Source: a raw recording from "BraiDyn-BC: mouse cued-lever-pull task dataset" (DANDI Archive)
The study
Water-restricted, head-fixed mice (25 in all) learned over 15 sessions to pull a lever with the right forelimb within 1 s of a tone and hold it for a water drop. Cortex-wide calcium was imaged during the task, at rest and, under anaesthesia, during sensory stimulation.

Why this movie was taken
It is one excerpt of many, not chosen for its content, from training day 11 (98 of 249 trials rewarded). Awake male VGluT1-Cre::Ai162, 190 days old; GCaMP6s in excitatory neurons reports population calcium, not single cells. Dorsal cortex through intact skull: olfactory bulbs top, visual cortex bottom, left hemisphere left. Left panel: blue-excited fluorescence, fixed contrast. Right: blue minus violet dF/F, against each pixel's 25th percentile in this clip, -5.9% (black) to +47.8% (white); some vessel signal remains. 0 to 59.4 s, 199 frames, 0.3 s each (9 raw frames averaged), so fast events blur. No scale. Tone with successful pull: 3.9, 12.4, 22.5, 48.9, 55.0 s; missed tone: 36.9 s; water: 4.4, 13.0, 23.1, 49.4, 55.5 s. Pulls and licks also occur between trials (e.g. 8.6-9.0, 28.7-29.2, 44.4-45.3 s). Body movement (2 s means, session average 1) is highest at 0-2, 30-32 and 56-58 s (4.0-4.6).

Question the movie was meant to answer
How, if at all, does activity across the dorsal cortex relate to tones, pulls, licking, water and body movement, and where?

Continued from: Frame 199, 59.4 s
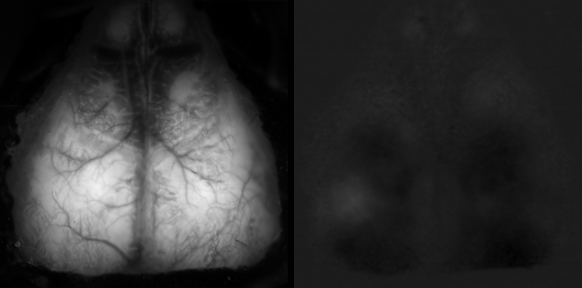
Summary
Excitatory neurons across the dorsal cortex, reported by GCaMP6s as pooled calcium, moved between three states. In the first, lateral frontal, somatosensory and paired limb/trunk cortex were active on both sides for seconds after rewarded pulls (13.5, 23.7, 49.8, 55.8 s), and similarly during uncued pulls with licking or strong movement (28.8–31.2, 45.3 s). Limb/trunk activity often outlasted frontal activity, probably carrying body feedback. In the second, nearly the whole cortex fired in eleven brief volleys (8.7, 11.4, 16.2, 18.6, 21.9, 33.0, 35.4, 36.9, 38.7, 40.5, 42.3 s). These rose within one or two frames, were strongest in visual or frontal cortex, and collapsed within about a second, probably through inhibition or synaptic fatigue. In the third, cortex was quiet, often below its clip baseline after volleys (19.8, 36.6, 38.4 s), which suggests reduced firing with some blood signal. The olfactory bulbs followed their own course, probably with sniffing. Visual and posterolateral cortex also surged alone soon after pulling ended (25.2, 57.3 s).

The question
The movie answers partly. Sustained activity relates best to actions and body movement, in bilateral frontal, somatosensory and limb/trunk cortex: the pattern is similar with tone and water (13.5, 23.7, 55.8 s) and without them (28.8, 45.3 s). Its onset can precede water (55.2 s), and water added no obvious activity. Successful tones evoked no clear separate response; a volley rose in the same frame as the missed tone (36.9 s), probably by overlap with a series spaced 1.5–1.8 s. Left limb cortex led only briefly at one pull onset (44.4 s). Seven of the eleven volleys began within about 0.3 s of a pull onset (8.6, 16.2, 18.5, 32.7, 38.7, 40.3, 42.2 s), where about two would be expected by chance. Four had no pull (11.4, 21.9, 35.4, 36.9 s) and came at low body movement, so a pull is not required. Pull, lick, water and movement overlap in time, five rewarded trials and one miss are few, and 0.3 s averaging hides order.

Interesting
1. Volleys recur, sometimes about 1.8 s apart, and often accompany brief uncued pulls. In a rest recording of the same mouse, large cortical rises also accompany pulls, so reward is not needed. Volleys may drive small forelimb movements, or share an arousal or motor trigger with them. Interictal-like events in other GCaMP6 lines are similarly large and brief but usually weak in visual cortex and without obvious behaviour (PMC5604087), so they match only in part. The coupling is fairly secure, the cause uncertain. Electrical recording, limb and whisker video, and another indicator line would test this.

2. Before two volleys without pulls, frontal and lateral cortex were active while visual cortex dipped (11.1, 21.3 s), then visual cortex surged. The dip could be inhibition followed by rebound. I am moderately sure of the sequence, seen twice, but not of the mechanism. Full-rate averages across many volleys and interneuron imaging could test it.

3. Limb/trunk cortex leads during movement (31.2 s) yet is dimmer than its neighbours in volleys. Its absolute signal in volleys varies from about 5% (16.2 s) to 20% or more (21.9, 42.3 s), the latter above its level in movement, so it is recruited, only less than other areas. It may receive different thalamic or inhibitory input. The relative contrast is secure, the explanation a guess. Aligning these patches to sensory maps and silencing their thalamic input would test it.

